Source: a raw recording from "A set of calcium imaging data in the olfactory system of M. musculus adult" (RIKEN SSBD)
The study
In vivo two-photon GCaMP imaging of the adult mouse olfactory system (sensory neurons, their axon terminals in glomeruli, mitral/tufted cells), comparing activity during nasal airflow and during odors at several dilutions.

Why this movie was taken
It is one trial of a series with guaiacol or acetophenone under periodic or continuous airflow. Here the labels indicate guaiacol 1:1000 with periodic airflow, one artificial sniff per 0.6 s. The signal is thought to come from mitral/tufted cell dendrites in glomeruli; the GCaMP variant is not recorded. Both panels show the same 509 x 24 µm strip (0.66 µm per pixel). Top: fluorescence in gray, fixed contrast, lightly smoothed. Bottom: dF/F against the mean of 47-52 s, blurred by 4 µm: black no change, red +30%, yellow +80%, white +150% or more, blue -25%, cyan -50%. There are 207 frames, 0.106 s apart, each the mean of 3 scans, covering 47.0-68.8 s of a 76 s recording. Odor onset is not recorded; about 54 s is inferred from sampled trials of the series. Motion and bleaching are not corrected, and detector offset is not subtracted.

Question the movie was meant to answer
Does the calcium signal in this strip change around odor delivery under periodic airflow, and if so where, when and in which direction?

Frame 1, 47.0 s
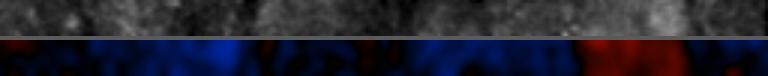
The strip probably crosses several glomeruli of the olfactory bulb, where mitral and tufted cells spread their apical dendritic tufts. From other work, each glomerulus collects axons from sensory neurons expressing one odorant receptor. Those axons release glutamate onto the tufts, while periglomerular and short-axon cells supply inhibition, so an odor can excite some glomeruli and suppress others. Calcium entering the depolarised dendrites brightens GCaMP. Sensory neurons can also respond to the mechanical force of airflow [PMC7378796], so artificial sniffs every 0.6 s may drive rhythmic input without odor. The experiment asks how guaiacol changes that ongoing activity.

Before the inferred odor onset, the tufts are already unequally active. One domain about 70 µm wide, a plausible glomerular size, has calcium roughly 10% above its own 47-52 s mean and ends sharply against its neighbours. Several other stretches sit 5-10% below their means, most clearly one domain toward the opposite end, and the rest are near baseline. These opposite departures argue against a uniform brightness change. They could reflect different sniff phases or spontaneous activity, though local tissue movement is possible; one frame cannot show rhythm. Resting fluorescence also varies along the strip, which may reflect GCaMP expression or dendrite density as much as calcium.

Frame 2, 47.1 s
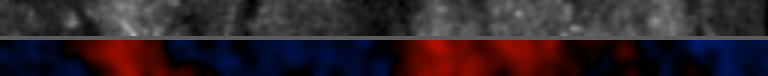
Calcium is rising and falling in different glomerular domains at different moments, so the tufts are not brightening together. Within one 0.1 s step, the previously raised domain falls back to its mean, while two other regions climb from about 5% below their means to roughly 12-16% above. One is about 60 µm wide, near the opposite end; the other spans about 100 µm mid-strip and has two lobes, perhaps adjoining glomeruli. Raw fluorescence brightens in both, and the most suppressed domain recovers toward its mean.

Rapid calcium entry into newly depolarised tufts could explain the rises, with airflow-driven input reaching each glomerulus at its own sniff phase. The fall is only about 10% of baseline, which a fast GCaMP could follow; a small focus shift is not excluded, but fine landmarks stay nearly in place laterally. The earlier raised domain was therefore a transient state, not sustained activity. Two frames cannot establish a 0.6 s rhythm, and this is still well before the inferred odor onset.

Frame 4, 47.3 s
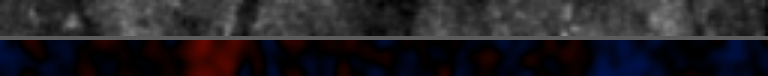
The transient in the two raised regions ends, while tufts in a narrower neighbouring territory reach their peak. The two-lobed mid-strip region holds near +12 to +16% for about 0.1 s, then drops to its mean within the next 0.1 s. The region nearer the end starts fading sooner. Beside it, a stretch about 35-40 µm wide climbs from below its mean to roughly +9%, ending near a dark gap that may be a vessel or a border between glomeruli. Toward the other end, another domain slips slightly below its mean.

This staggered order fits tufts receiving airflow-driven input at different sniff phases, perhaps with inhibition cutting some responses short. A fine bright streak beside the gap brightens with the narrow rise. It lies inside that territory and could be a dendrite filling with calcium, or a structure moving slightly into focus. Only half a sniff cycle has been seen, so rhythm remains untested.

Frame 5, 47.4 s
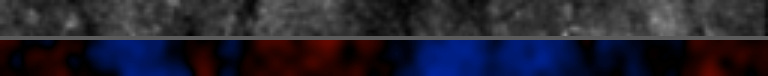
The two domains that peaked around 47.1 s have now swung toward a trough, while other tufts begin to fill with calcium. The two-lobed mid-strip region and the roughly 60 µm domain nearer one end drop from around their means to about 8-12% below, and raw fluorescence dims in both. The narrow neighbour loses most of its rise. Meanwhile a stretch about 70-90 µm wide across the dark gap, and another at the far end that was below its mean, climb about 5% above theirs.

The same territories rising and falling as units fits glomeruli driven at different sniff phases. A dip below the mean need not be active inhibition: if that mean includes airflow-driven peaks, tufts between inputs will sit below it. The gap and the fine streak beside it lose definition, so slight tissue movement could add to the drop, but a change of about 10% in 0.1 s is within reach of a fast indicator. Less than one cycle has passed, so repetition remains unproven.

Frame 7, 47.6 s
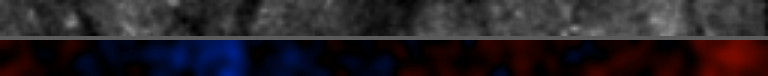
The tufts that were in their trough are now refilling with calcium, roughly one sniff period after they last rose. The mid-strip domains and the 60 µm domain first sank further, to about 15% below their means at 47.5 s, then recovered to near baseline in about 0.1 s, with raw fluorescence brightening mid-strip. The narrow neighbour joined the trough later and is still low, just as it peaked later around 47.3 s. This repeated lag supports different sniff phases, though one repeat is not a rhythm.

At 47.5 s the domains at the far end rose while mid-strip tufts fell, with a sharp border between them. The outermost reached about 18% above its mean and is still about 10% above, while its inner neighbour and the domain across the dark gap return toward baseline. Such opposite changes rule out a uniform brightness shift, but local focus changes remain possible. If airflow drives the cycle, mid-strip tufts should peak next. This precedes the inferred odor onset.

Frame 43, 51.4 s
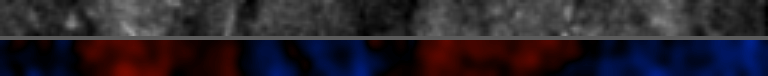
The tufts are still cycling in the same glomerular domains as four seconds earlier, and the repeat is now a rhythm. The mid-strip domains peak about 12% above their mean near 50.7-50.8 s, fall to roughly 15% below by 51.1 s, and peak again near 51.3 s. Over many cycles the period is 0.60 s, matching one artificial sniff. The 60 µm domain rises and falls with them, while its narrow neighbour lags by just under 0.1 s. Both ends of the strip and the domain across the dark gap run in near-antiphase.

Stable borders and repeated lags suggest that each glomerulus receives airflow-driven excitation, probably shaped by local inhibition, at its own phase. In trials of the same strip under continuous airflow, this 0.6 s swing is essentially absent, so the airflow pulses, not the heartbeat or free breathing, pace it. Each pulse could still nudge the tissue slightly, but not enough to move landmarks by more than a fraction of a micrometre sideways. The timing pattern persists without a lasting shift in any domain before the inferred odor onset, giving guaiacol an oscillating baseline to act on.

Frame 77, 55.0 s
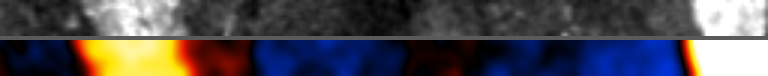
Guaiacol has probably now reached the epithelium and is driving selected glomeruli far beyond their airflow cycle. Until 54.6 s the tufts stayed within their usual range. At 54.7 s calcium surges in the 60 µm domain, which passes +100% by 54.8 s and holds near there for about 0.2 s. The outermost domain at the far end starts about 0.1 s later and exceeds +150% by 54.9 s, with bright raw fluorescence and a sharp border. The same order appears in repeat guaiacol trials, but before odor this domain lagged by about 0.3 s, so the odor delay is shorter than its sniff-phase lag. Landmarks stay in place, so a focus shift cannot easily explain rises this large and confined.

Mid-strip tufts surge at 54.7 s too: one lobe reaches almost +60%, the other about +30%, then both return near their means by 55.0 s. This could be weaker receptor drive, the normal fall between sniffs, or inhibition cutting the response short. The far-end domain's inner neighbour has sunk to about 15% below its mean, twice as deep as any trough before odor and at a similar depth in repeat trials, so odor-evoked suppression is likely there. The stretch across the dark gap dips only to about -10%, a weaker case.

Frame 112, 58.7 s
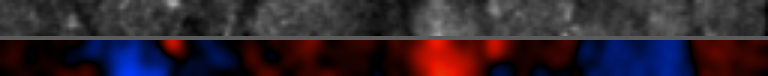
Guaiacol now drives a surge at each sniff, and adaptation redistributes the response among glomeruli. The 60 µm domain's peaks shrink cycle by cycle, from about +110% at 55.5 s to +67% near 56.6 s, +32% near 57.9 s and +21% by 58.4 s. The outermost far-end domain stays saturated until about 55.4 s, then decays to between baseline and +20%, still cycling later than mid-strip tufts. Mid-strip calcium hardly adapts: in every cycle one lobe climbs within 0.1-0.2 s to about +90-100% and the other to +40-50%, then decays over about 0.3 s. Since 57.8 s the stronger lobe has stayed slightly above its mean at the trough, where before odor it dipped to about -16%.

Because the same odor pulses keep exciting mid-strip tufts at full strength, odor has not ended; receptor adaptation or feedback inhibition within the fading glomeruli is more likely. In other work, glomerular habituation to longer odor exposure mostly reflected reduced sensory input [PMC4585128]. The far-end domain's inner neighbour stays about 5-15% below its mean at most moments, making sustained suppression likely. Elsewhere, mitral/tufted suppression usually accompanied reduced glutamate input [PMC8059884], so lateral inhibition is not the only candidate.

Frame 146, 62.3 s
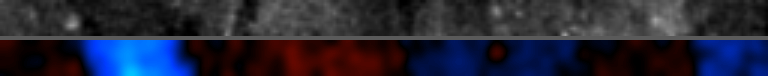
Odor drive has stopped, and the glomeruli that guaiacol drove hardest have fallen below their pre-odor level. Mid-strip tufts surge for the last time at 60.2-60.3 s. At the same moment the 60 µm domain loses its remaining pulses, which had already dwindled to about baseline at their peaks, and sinks to about 30% below its mean by 61.0 s, over 40% at its core, with dim raw fluorescence and almost no rhythm. The stronger mid-strip lobe skips a beat, sinking to about -20%, then regains its ordinary airflow swing of about -15 to +17% by 62.1 s. The outermost far-end domain rises once more at 60.6 s, then settles 5-15% below its mean with weak cycling.

Because the surges, the 60 µm domain's last pulses and the inner neighbour's dip all end together, odor offset near 60.4 s is the simplest reading, and the same sequence recurs in a repeat trial. Airflow clearly continues, so the strongly activated sensory neurons may be desensitised and no longer relay it. Lingering inhibition or a mitral/tufted afterhyperpolarisation could contribute. Continuous-airflow trials show a similar undershoot without any pre-odor rhythm, so tonic activity is lost too. Neighbours near baseline argue against general bleaching or a large focus drift.

The inner neighbour's return to its mean strengthens the case that its dip was reversible, odor-linked suppression.

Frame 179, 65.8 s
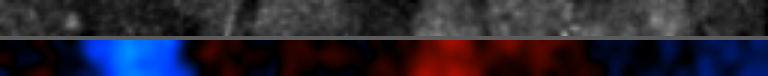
The glomeruli that guaiacol drove hardest are now recovering at different rates. In the outermost far-end domain, tufts have regained part of their airflow rhythm: after weak cycling around 10% below the mean, calcium rises from about -10% to +7% at 65.5 s, then falls again. Its old timing survives, since it peaks while mid-strip tufts are in their trough. Its inner neighbour also peaks then, at about +12%, so that glomerulus is no longer held down.

The 60 µm domain stays roughly 30% below its mean with almost no rhythm, hardly shallower than before. Its narrow neighbour still cycles and mid-strip tufts swing from about -11% to between +14 and +26%, so airflow persists and the loss is local. That silence also shows that airflow-linked tissue movement alone produces little signal in this glomerulus. Different receptors probably desensitise and clear guaiacol at different speeds. Prolonged inhibition within the silent glomerulus remains possible; a brief afterhyperpolarisation alone now seems less likely after several seconds. The far-end recovery further favors odor having ended, though its offset is unrecorded.

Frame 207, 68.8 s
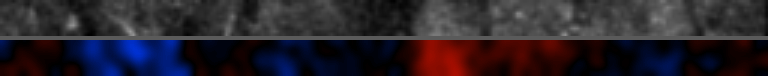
The airflow rhythm has returned in one guaiacol-responsive glomerulus and is partly back in the other. In the outermost far-end domain, tufts now swing from about 8% below their mean at 68.1 s to 15% above at 68.5 s, a higher peak than three seconds ago and within the pre-odor range, still in antiphase with mid-strip tufts, the stronger lobe of which peaks at about +26% near 68.7 s.

The 60 µm domain remains below its mean, but its cycles have grown over the last three seconds from barely detectable to a swing between about -26% and -11%, around half to two-thirds of its pre-odor swing, shallowest when mid-strip tufts peak, as before odor. Its sensory neurons are probably regaining sensitivity, or local inhibition is easing. A fine streak inside it, perhaps a dendrite, now brightens with each cycle. Since it did not pulse while this glomerulus was silent and airflow continued, returning calcium explains it better than focus movement.

Guaiacol therefore probably acted selectively: strong excitation in two domains, stronger cycling mid-strip, likely suppression in one neighbour, then a loss of airflow responses that outlasted the excitation. Without an odor-free trial, some slow drift remains possible.

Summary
Each glomerulus gathers sensory axons expressing one odorant receptor, and its mitral/tufted dendrites admit calcium when those axons drive them. From 47.0 to 54.6 s, tufts in stable domains cycled every 0.60 s, by about 15% either way at most, matching the artificial sniff; under continuous airflow this rhythm is absent. Mid-strip tufts and the 60 µm domain rose together, while both ends ran in near-antiphase. At 54.7 s the 60 µm domain surged past +100%, and the outermost far-end domain exceeded +150% by 54.9 s, probably driven by guaiacol. Both then faded over a few seconds: the 60 µm domain still pulsed with each sniff, its peaks shrinking to about baseline by 60.3 s. Mid-strip tufts instead surged about equally in nearly every cycle, one lobe to +90-100%, until 60.3 s, while the far-end domain's inner neighbour sat about 10% below its mean. At about 60.4 s the surges and that dip ended together, and the 60 µm domain's rhythm collapsed as calcium settled about 30% below its mean. Both strongly driven glomeruli had lost most of their airflow response by 62.3 s, while mid-strip tufts had returned to their ordinary cycle. The far-end one had regained its rhythm by 68.5 s, whereas the 60 µm domain had regained about half of its swing and was still below baseline.

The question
Yes, calcium changes, and the direction depends on the glomerulus. It rises abruptly at 54.7-54.8 s in the 60 µm and outermost far-end domains, and sniff by sniff from 54.7 to 60.3 s mid-strip. It falls modestly in the far-end domain's inner neighbour over the same period. An undershoot then selects the two strongest early responders (from about 60.5-61 s), and 65.8-68.8 s shows unequal recovery. A repeat guaiacol trial shows the same domains, order and undershoot. The movie answers where, when and in which direction clearly for excitation and undershoot, and reasonably for suppression. It cannot settle the cause: odor timing is unrecorded (the responses suggest about 54.7-60.4 s), there is no odor-free trial, motion is uncorrected, and undershoot sizes depend on the baseline and unsubtracted offset.

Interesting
1. The 60 µm domain's rhythm survives while its response declines, then vanishes within about one sniff near 60.4 s, just as mid-strip surges end. Odor removal could have exposed desensitised sensory neurons that airflow alone cannot drive. The collapse and its coincidence are clear; desensitisation is only moderately likely. In acetophenone trials of this strip, mid-strip tufts fell about 40% below baseline and lost their rhythm after at most one modest rise, so strong prior excitation is not always needed; receptor-level inhibition or bulbar inhibition could do it. Imaging axon terminals with recorded valve times, and varying odor duration, would test it.

2. The two strongest early responders recover at different rates. Receptor-specific desensitisation, odorant clearance or local inhibition could explain this. I am confident of the difference, less so of its cause. Airflow-only probes at set delays, across dilutions and with GABA receptors blocked, would separate these.

3. Neighbouring glomeruli keep different sniff phases, but odor compresses them: the outermost domain trails the 60 µm domain by about 0.3 s under airflow alone and by only about 0.1 s at odor onset. Phase may reflect epithelial position, receptor mechanosensitivity or inhibition. Stable phases are certain; the short odor lag recurs in a repeat trial but is one sample interval. Faster imaging, reversed airflow and a calcium-insensitive second label would test phase and measure any airflow-linked focus movement.

